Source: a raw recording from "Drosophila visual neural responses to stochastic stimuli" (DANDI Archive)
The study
The authors alter ion channel expression in single cell types of the fly's motion-detection circuit, and ask how the timing of excitatory and inhibitory inputs relates to speed tuning. T4 (light edges) and T5 (dark edges) are direction-selective cells; T4 receives excitation from Mi1 and Tm3 and inhibition from Mi4 and CT1.

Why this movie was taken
It is one of many recordings made to compare T4/T5 responses between manipulated and control flies. By its label, this female is a genetic control carrying the cac RNAi transgene with no target cell type. T4 and T5 express GCaMP6f (brighter when calcium rises), imaged by two-photon microscopy (930 nm) in the optic lobe of the living fly. Left: fluorescence, fixed contrast. Right: dF/F against each pixel's 25th percentile in the clip, from -49.2% (black) to +349.7% (white), dim pixels damped. The clip covers 0-59.69 s, the first 780 of 12762 raw frames, averaged in fours (about 0.31 s per frame) with 1 px smoothing; times assume 13 Hz (a header says 3 Hz). The session included isolated bars, but stimulus type and times in this clip are not stored. Stripes or uniform flicker are probably stray stimulus light. Stored frames appear motion-corrected, so black margins and jumps can occur. No scale; orientation may be rotated or mirrored.

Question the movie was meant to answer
Where and when, if at all, does T4/T5 calcium change in this control fly during the visual session?

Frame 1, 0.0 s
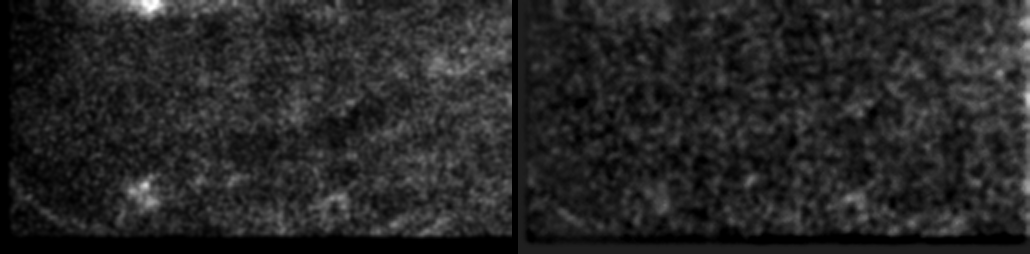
T4 and T5 neurons turn light arriving from neighbouring points in space into a direction signal. T4 dendrites in the medulla combine Mi1 and Tm3 excitation with Mi4 and CT1 inhibition, each offset in space and time. T5 does the equivalent for dark edges in the lobula, and both send axons to four direction-specific layers of the lobula plate. Motion in the preferred direction depolarizes the cell, opens voltage-gated calcium channels and brightens GCaMP6f. Cac forms the pore of a major presynaptic calcium channel, so knocking it down in one cell type could change the timing of what T4/T5 receive. With no target cell type here, the RNAi should stay silent, and this fly should show normal timing and speed tuning.

At the start, the population looks mostly quiet: GCaMP6f is dim and grainy across the neuropil, and dF/F is near baseline with no organized layer or column active. Two compact patches are bright in raw fluorescence but only weakly raised in dF/F, so they probably hold more indicator or steadily higher calcium, perhaps as terminals or neurites packed together. A faint, slightly raised patch in the close-up could be weak activity or noise. The brighter strip at the field edge may reflect motion correction rather than calcium.

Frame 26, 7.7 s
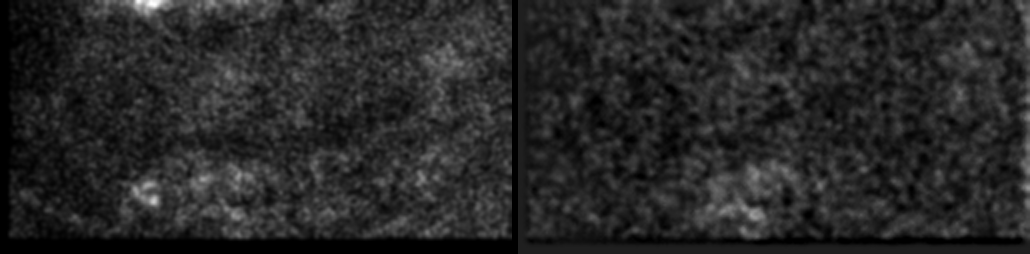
T4/T5 calcium now rises in one part of the neuropil. By 7.7 s GCaMP6f has brightened across a broad patch beside the lower compact spot, in both raw fluorescence and dF/F, while most of the rest stays near baseline. Two weaker local responses came before it. A short band on the side far from the compact spot was active at 1.5-1.8 s and nearly gone by 2.2 s. Another, somewhat closer, appeared at 6.5 s and faded. From there, faint activity shifted step by step toward the compact spot at 6.8-7.1 s, then strengthened at 7.4 s and widened at 7.7 s, so the patch itself built up in about half a second.

A local rise fits retinotopy: neighbouring T4/T5 cells view neighbouring points, so an edge crossing a small part of visual space would depolarize only that group. The short shift toward the compact spot hints at a handover between neighbours, but the middle steps are close to the noise. The patch's two sub-bands might be separate layers. With no stimulus record, spontaneous activity remains possible. The compact spots stay bright without a matching dF/F rise, supporting dense indicator or steadily high calcium.

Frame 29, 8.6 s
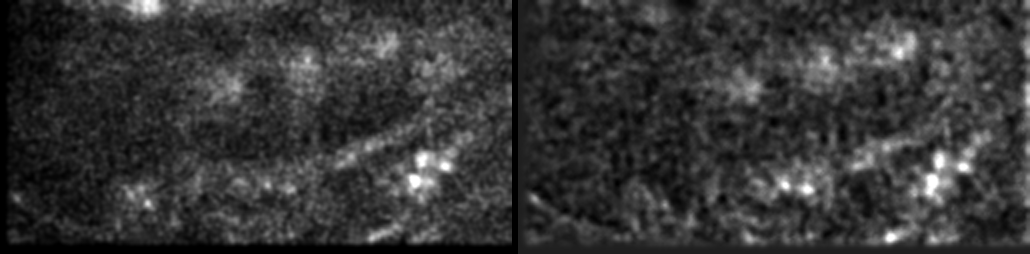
T4/T5 calcium switches from one local group to several at once. The earlier patch has faded to near baseline by 8.0 s, so that response was brief. A faint patch in the upper neuropil appears at about that time. By 8.3 s calcium is rising in a row of diffuse patches there, along a curved band below them, and in a cluster of compact spots beyond the band. All are stronger at 8.6 s, in both raw fluorescence and dF/F, while the tissue between stays dark, which argues against stray light.

The band probably follows a neuropil layer, where many neighbouring neurites are active together, and the spots could be axon terminals with dense calcium entry. The patches may be the same cells' dendrites or other T4/T5 groups. Such a spread in under a second suggests a larger visual stimulus driving many columns, perhaps a moving edge, though no stimulus record confirms this. The lower compact spot stays out of the rise, as before.

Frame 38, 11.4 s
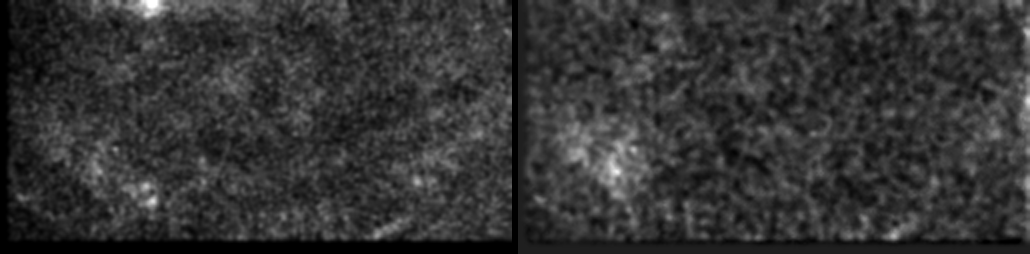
The widespread T4/T5 response ends and activity restarts in a separate group. Calcium stays raised in the upper row, curved band and spot cluster until about 9.8 s, and the cluster extends along its arc toward the neighbouring edge of the field. The band and most of the upper row then fade over the next half second or so, while the spots last longest, weakening by 10.5-11.1 s. GCaMP6f usually decays within a second, so that plateau suggests continued calcium entry, probably from sustained or successive input. The later fade in the spots could reflect calcium lingering in terminals or later-driven cells.

By 11.1 s a compact group on the opposite side brightens, absent at 10.5 s. At 11.4 s its calcium has dropped and a broader patch has risen next to it, nearer the lower compact spot but still on the side away from the 7.7 s response. The compact spot has not moved, so tissue shift is unlikely. Neighbouring columns were probably recruited in sequence, as a moving edge would do, though two time points without a stimulus record cannot prove it.

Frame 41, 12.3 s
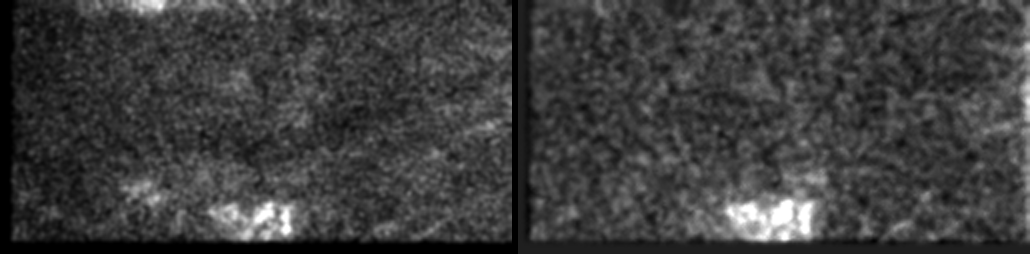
The T4/T5 population now carries a travelling calcium response, with each neighbouring group taking over as the last one falls silent. The 11.4 s patch is nearly back to baseline by 11.7 s, when neurites beside the lower compact spot light up. By 12.0 s a larger group beyond them is active, and by 12.3 s the activity lies farther along the same arc, in several very bright clumps. The compact spot stays nearly in place as activity passes it, so this is not tissue drift.

Four successive positions strengthen the earlier idea of a moving edge or bar sweeping across the retinotopic map, though a spontaneous wave is not excluded. Such a stimulus would briefly depolarize each column's T4/T5 cells, and calcium would be cleared within a fraction of a second. The clumps are probably clustered terminals or neighbouring columns. Their stronger dF/F could mean better-driven cells or more neurites in focus.

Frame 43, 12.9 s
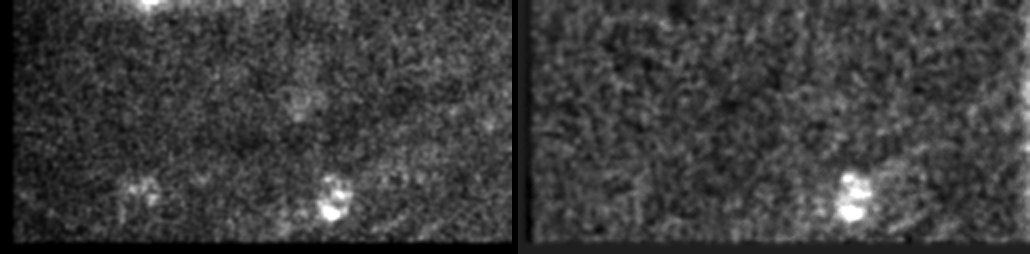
The travelling T4/T5 response continues along the same arc, with calcium falling behind it as new neurites are recruited ahead. The broad clumps of 12.3 s have mostly faded by 12.6 s, when a weaker group spans their leading end and the tissue just beyond. By 12.9 s activity sits farther on, in a narrow set of very bright spots, and the earlier sites are near baseline. The centre of activity advances in every frame, by somewhat uneven steps, while the lower compact spot stays put. This fits a bar or edge crossing the map, though the steps are too uneven to show a constant speed and a spontaneous wave remains possible.

The spots at 12.9 s are stacked across the arc, so they may be terminals of one retinotopic position in different layers, or branches of a few strongly driven cells. The sub-second clearance I described earlier depends on the assumed 13 Hz; at 3 Hz it would be about four times slower. A faint mid-neuropil patch has almost no matching dF/F rise, so I would not call it a response.

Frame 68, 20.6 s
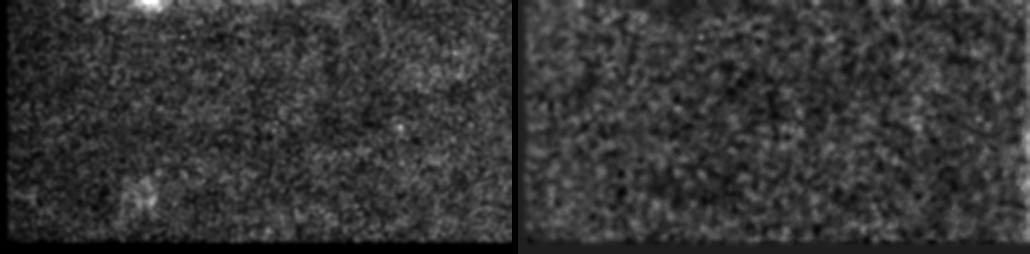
The travelling T4/T5 response slows and fades here, and the population returns to rest apart from one site. From 13.2 to 14.5 s weaker activity spreads farther along the arc, as a faint band ahead of the 12.9 s cluster, and the band is gone by about 15.7 s. The cluster loses about 45% of its rise within one frame, holds most of the rest until 14.5 s, and is down to about a fifth by 15.7 s. It then flickers near the noise, with one clear brief rise at 18.5 s. By 20.6 s no local group stands out.

The weak band ahead suggests that the edge or bar went on past the brightest cells, which drove fewer neurites or ones partly outside the imaged plane. The cluster's plateau and its later rise need some continued or renewed input, so slow calcium clearance alone cannot explain them. The grey level in dF/F remains high across the whole field. Raw fluorescence has risen since about 10-15 s by nearly the same amount in tissue with almost no indicator, so this is probably light from the display and not raised T4/T5 calcium. The lower compact spot stays visible without a dF/F rise of its own, as expected for dense indicator or steady calcium.

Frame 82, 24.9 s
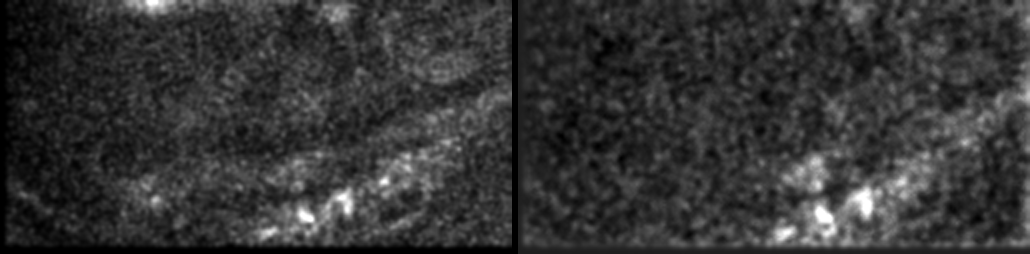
T4/T5 calcium travels along the arc a second time. From about 22.2 to 23.4 s a few small spots and a diffuse band far along the arc strengthen only weakly, one spot lying at the 12.9 s site. At 23.7 s a broad patch lights up on the near side of the lower compact spot, close to where the first sweep started. At 24.0 s activity has reached the compact spot, at 24.3 s the tissue just beyond it, and at 24.6 s farther still. By 24.9 s the very bright spots in the band and a softer patch parallel to it are active, while the starting patch is back near baseline.

Five successive positions repeat the direction and pace of the 11-13 s sequence, so a second edge or bar crossing the same columns is likely. The uniform background falls over the same seconds, even where there is almost no indicator, so the display is probably dimming. A dark edge driving mainly T5 would fit, but the indicator does not separate T5 from T4. The far band was already rising ahead of the sweep, so earlier-driven cells or a second stimulus feature probably contribute. The parallel patch and spots may be different layers or compartments at similar retinotopic positions.

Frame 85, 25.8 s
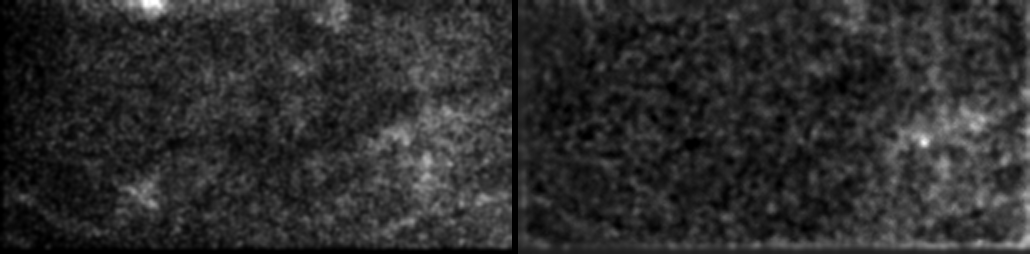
The second T4/T5 response moves on along the arc, switching off first at the end nearer the lower compact spot. The parallel patch and the nearest bright terminals or neurites are largely dim by 25.2 s, when calcium is highest in the next stretch of the band. By 25.5 s that stretch has weakened too, leaving a broad, softer patch beyond it, and by 25.8 s only a weak patch and one small spot stand out there.

This extends the sweep and strengthens the idea of a second edge or bar crossing the map. The far band was already slightly raised, but it gains calcium in turn before losing it: the stretch next to the cluster peaks at 25.2 s and the farther one at 25.5 s, with about half again as much signal as a second earlier. New recruitment therefore takes part, not only an ordered switch-off. The cluster that lingered after 12.9 s now falls to about a tenth of its peak within 0.9 s. Being the same site, it probably received briefer input this time. The band also blurs in raw fluorescence, so a small focus shift may exaggerate the fall.

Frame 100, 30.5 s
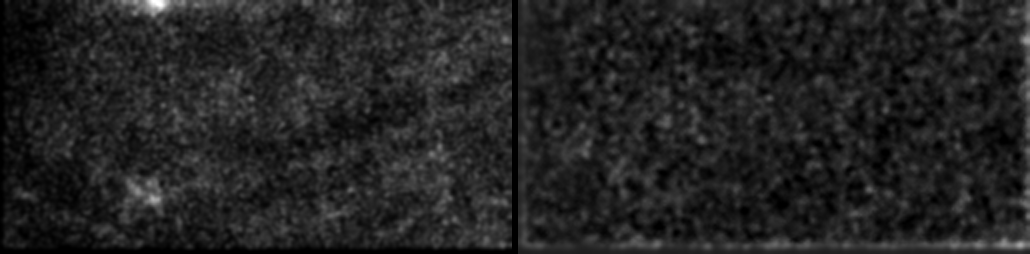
T4/T5 cells return to rest after the second response, mostly within the first second. By 26.5 s the broad calcium rise at the far end of the arc has nearly gone, in both raw fluorescence and dF/F. One small patch beside it stays weakly raised until about 28.0 s and is faintly visible again at 29.5 s, though by then it barely exceeds the noise. Lingering terminal calcium or weak continued input could explain it.

From about 28.3 to 29.8 s, faint patches come and go on the side nearer the lower compact spot, without an ordered handover, so I would not call them a new response. By 30.5 s dF/F is near baseline throughout. Two response bouts, each followed by quiet, fit separate stimulus presentations, though spontaneous bouts remain possible. The compact spot persists without a matching dF/F rise, so the tissue is still in view.

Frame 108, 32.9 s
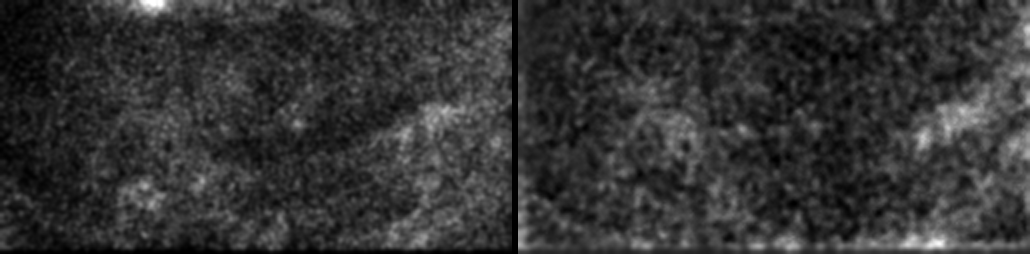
T4/T5 calcium rises again after the second rest, now mainly on the side far from the lower compact spot. That region stays near baseline through 32.0 s. By 32.6 s a broad rise has appeared at its outer margin, and by 32.9 s it has sharpened into a slanted band with bright clumps reaching farther inward. A second active zone lies below it across a darker gap. Raw fluorescence brightens in the same places, and the gap argues against uniform stray light. The two zones may be separate layers or compartments of cells viewing similar points, as at 8.6 s.

The inward spread suggests columns being recruited toward the compact spot, opposite to the earlier sweeps. An edge or bar moving the other way could do this, but two time points cannot separate it from staggered onsets or spontaneous activity.

A weak, diffuse patch above the compact spot, faint from about 31.4 s, is a little clearer by 32.6-32.9 s. It may be a modest second response, though it remains close to the noise.

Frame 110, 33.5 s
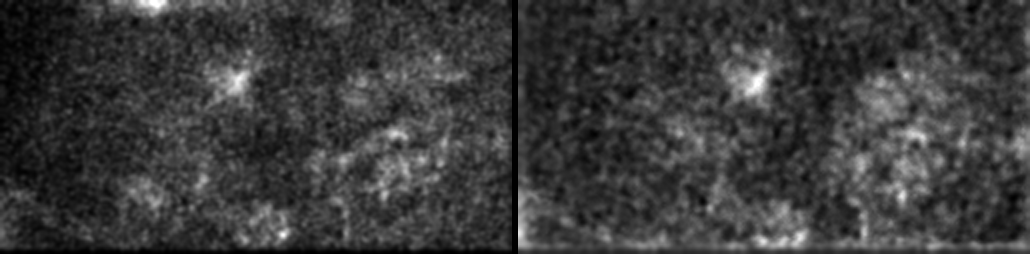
T4/T5 activity spreads inward toward the lower compact spot and recruits a separate group. At 33.2 s the slanted band has softened, extending only slightly inward. By 33.5 s calcium has dropped at its outer part and risen in a broad set of clumps farther in. The lower zone shows a similar handover: its outer stretch fades while a clustered patch brightens nearer the compact spot. Parallel advances in two zones strengthen the idea of an edge or bar moving opposite to the earlier sweeps, although the step is abrupt and staggered onsets remain possible.

A compact patch with short extensions also lights up in the upper neuropil, at best faintly hinted at 33.2 s. It is bright in both raw fluorescence and dF/F, so it is probably a burst in a few cells' arbors at another retinotopic position or layer. The compact spot stays in place, arguing against lateral drift, but a small focus shift could sharpen these new structures. The weak patch above it has not grown, so its response remains doubtful.

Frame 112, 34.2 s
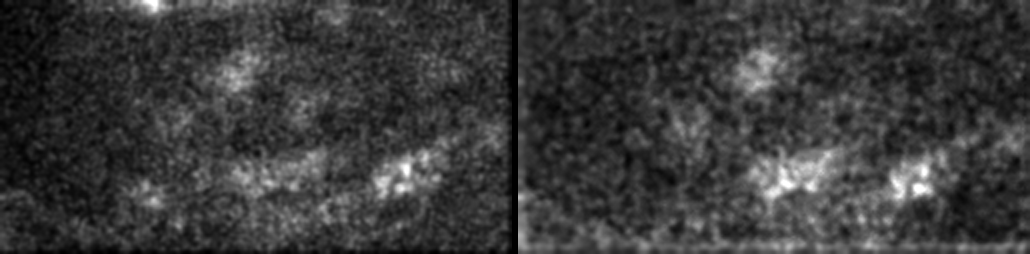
T4/T5 calcium continues its inward handover, but one outer group stays active instead of falling silent. By 33.8 s the broad clumps of 33.5 s have given way to a compact, very bright band nearer the lower compact spot. By 34.2 s the outer part of that band has dimmed and its brightest neurites lie farther inward. A third successive step strengthens the case for an edge or bar moving opposite to the earlier sweeps, though a spontaneous wave remains possible.

The persistent clumps behind the band may be cells with another direction preference, driven by a second stimulus feature, or terminals where calcium clears slowly. The lower zone does not keep pace: its inner patch fades by 33.8 s while a brief hooked neurite lights up farther out, so the parallel advance I described is less convincing.

The upper patch strengthens at 33.8 s and then softens in the same place, which fits a local burst better than a focus shift.

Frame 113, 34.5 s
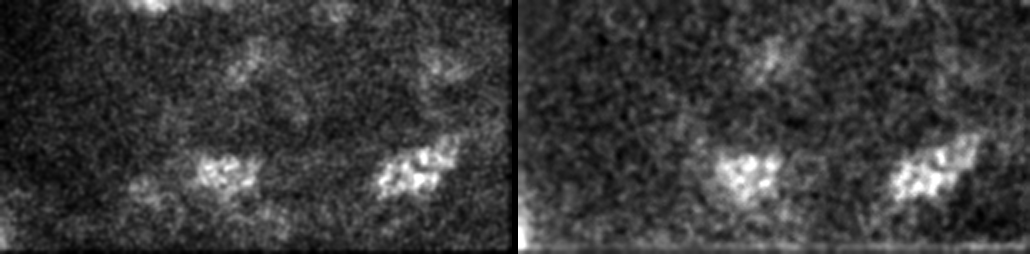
T4/T5 activity now sits in two separate groups: one continues inward, while the outer one gains calcium. The 34.2 s band has dropped close to baseline over most of its length, and a compact cluster of very bright terminals or neurites has risen at its inner end, next to the lower compact spot. That spot has barely moved, so tissue shift cannot account for this. A fourth successive inward step strengthens the case for an edge or bar moving opposite to the earlier sweeps, though a spontaneous wave remains possible.

The outer group has brightened and spread along the arc away from the compact spot, in both raw fluorescence and dF/F. This rise needs new calcium entry, so slow clearance, which I suggested at 34.2 s, cannot explain it alone. A second stimulus feature, perhaps another edge driving other T4/T5 cells, is plausible. The upper patch keeps weakening, as expected after a local burst.

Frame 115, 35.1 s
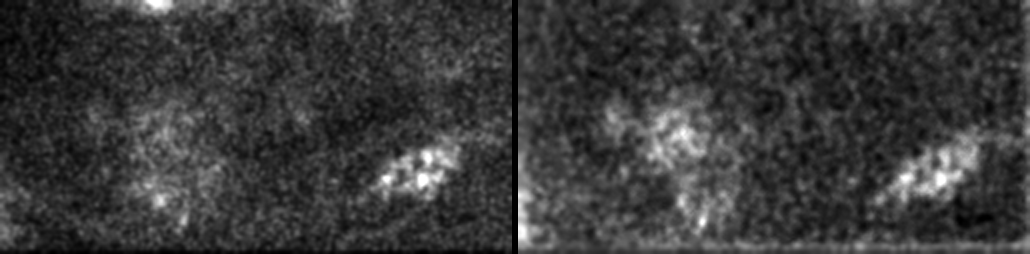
The inward-travelling T4/T5 response reaches and begins to pass the lower compact spot, becoming broader and weaker, while the outer group holds its calcium. The dense cluster of 34.5 s has lost most of its signal by 34.8 s. Softer activity then spans the tissue above and below the compact spot. By 35.1 s the upper part has moved slightly farther along, with a faint patch ahead of it, and the lower part is down to a few small spots. A fifth step in the same direction further favours an edge or bar crossing the map. The softer signal may come from sparser or weakly driven neurites, or from arbors partly out of focus.

The outer group stays in place and dims only slightly at its far end. Having been active for over a second, it probably receives continued input, perhaps from a slower or stationary feature, though spontaneous activity remains possible. The upper patch, gone by 34.8 s, behaved as a brief local burst.

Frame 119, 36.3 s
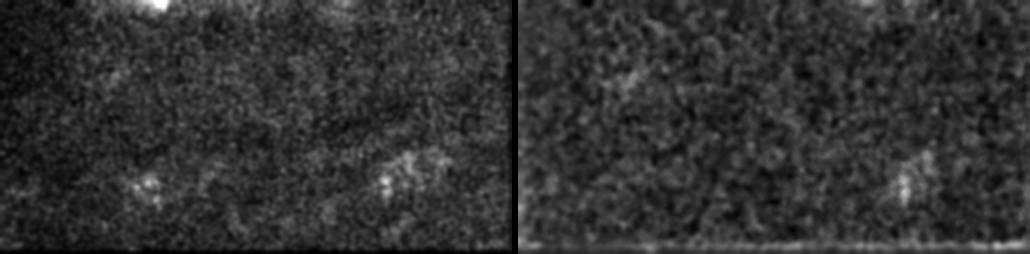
The inward T4/T5 response passes the lower compact spot and dies out, and the outer group releases most of its calcium too. By 35.4 s the upper activity has weakened into a diffuse arc centred beyond the compact spot, and by 35.7 s a last faint group lies farther on still, near the site where the outward sweeps began. The region is near baseline by 36.0 s. These last two steps are at least as long as the ones before, so the response keeps its pace while weakening. This fits an edge or bar leaving the visual space of these cells, though weakening input or neurites leaving the imaged plane could look similar.

The outer group stays bright at 35.4 s, then loses half its signal by 35.7 s. Its far end empties first, leaving a small, weak remnant at the end nearer the compact spot by 36.3 s. Its calcium falls at nearly the same time as the travelling response fades, so both may have depended on one stimulus presentation that ended, though coincidence is possible. The remnant could be lingering terminal calcium or weak residual input.

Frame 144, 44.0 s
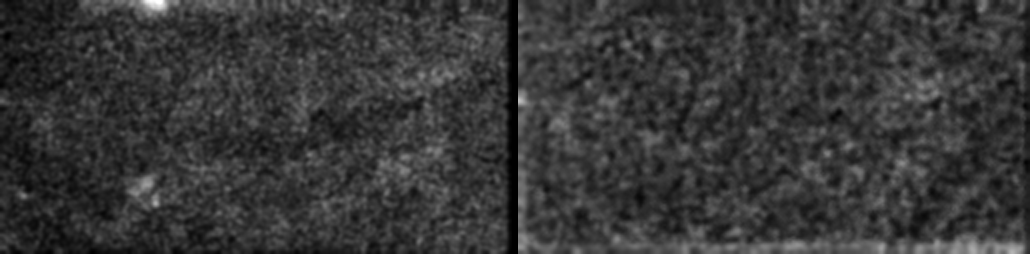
The outer T4/T5 group takes in calcium a second time before the population returns to rest. Its remnant at 36.3 s does not simply fade: at 36.6 s the group brightens again at nearly the same site, stays up until 37.2 s at close to two thirds of its earlier peak, and is down to weak traces by 38.2 s. A rise of this kind needs new calcium entry, so slow clearance cannot explain it. The travelling response had already ended, so the group probably received its own later input, perhaps from another stimulus feature or a feature that lingered in its part of visual space. A faint trace returns at 38.5-38.8 s and is gone by 40.0 s.

At 41.2-41.5 s a weak patch appears inward of that site in both raw fluorescence and dF/F, at the place that flickered after the first sweep. No handover follows. By 44.0 s no local group stands out. The even rise in background since about 34-38 s also affects tissue with almost no indicator, so it is probably display light. The lower compact spot persists, so loss of the tissue from view is unlikely to explain the quiet.

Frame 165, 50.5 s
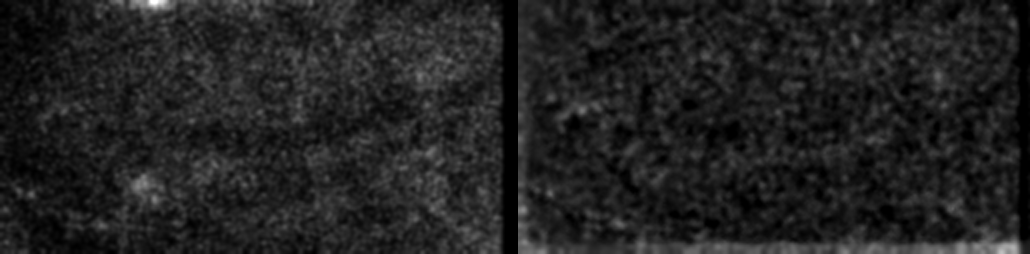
T4/T5 cells carry a fourth bout inward along the arc, past the lower compact spot, and return to rest within about five seconds. The neuropil is still quiet at 44.9 s. At 45.8 s a broad zone far from the compact spot is active, and by 46.2 s it has sharpened into a slanted band. At 46.5 s the band has weakened and activity lies nearer the compact spot. At 46.8 s a dense cluster lights up beside the spot, and by 47.1 s it reaches it, with the highest local dF/F so far. By 47.4 s activity straddles and passes the spot, and by 47.7 s it sits beyond it, mostly in one small group.

Seven successive positions make this a clear travelling response in the same direction as the third bout, as expected if an edge or bar crossed the same columns again. The background falls evenly from about 44.5 to 49.5 s, even where there is almost no indicator, so the display was probably dimming. A dark edge driving mainly T5 would fit, but the indicator does not identify the cell type.

From 48.3 s only a thin arc near the compact spot, a small cluster farther out and a few spots at the far margin remain. They overlap in time and are weak, so I would not read them as a return sweep. By 50.5 s only faint spots remain. The uniform dF/F dimming is the loss of background light, not inhibition.

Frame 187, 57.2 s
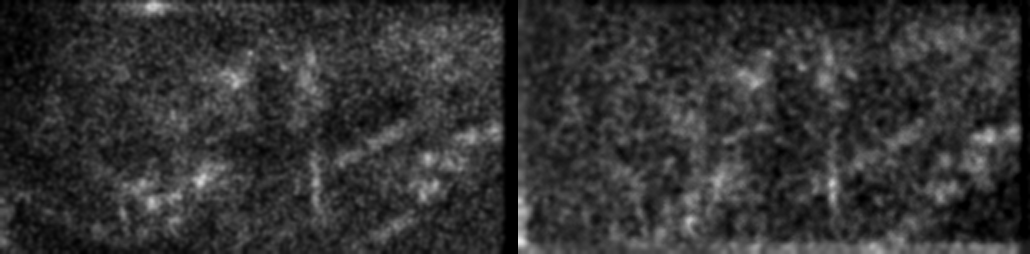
T4/T5 calcium stays low for about five seconds, then rises across much of the neuropil at once. Weak patches come and go beyond the lower compact spot at 53.8, 54.5 and 55.7 s, and at 56.0 s weak, diffuse patches lie in the upper neuropil. They do not form an ordered sequence. At 56.6 s the neuropil is almost quiet. At 56.9 s a thin straight process, tissue near the compact spot and the far side start to brighten together. By 57.2 s GCaMP6f is also brighter in upper clumps and in slanted bands and clumps at the far side.

Unlike the local handovers, this recalls the widespread response at 8.6 s. The rise begins in separate places within one frame, which argues against a single front travelling through. A large stimulus or several edges driving many columns is plausible, although spontaneous activity remains possible. The thin process may be a neurite linking layers. Dark gaps argue against uniform stray light. The upper compact spot has been smaller since the fourth bout, but the neuropil pattern moves by only about a pixel, so sideways movement cannot account for the new structures. A small focus change could still sharpen them.

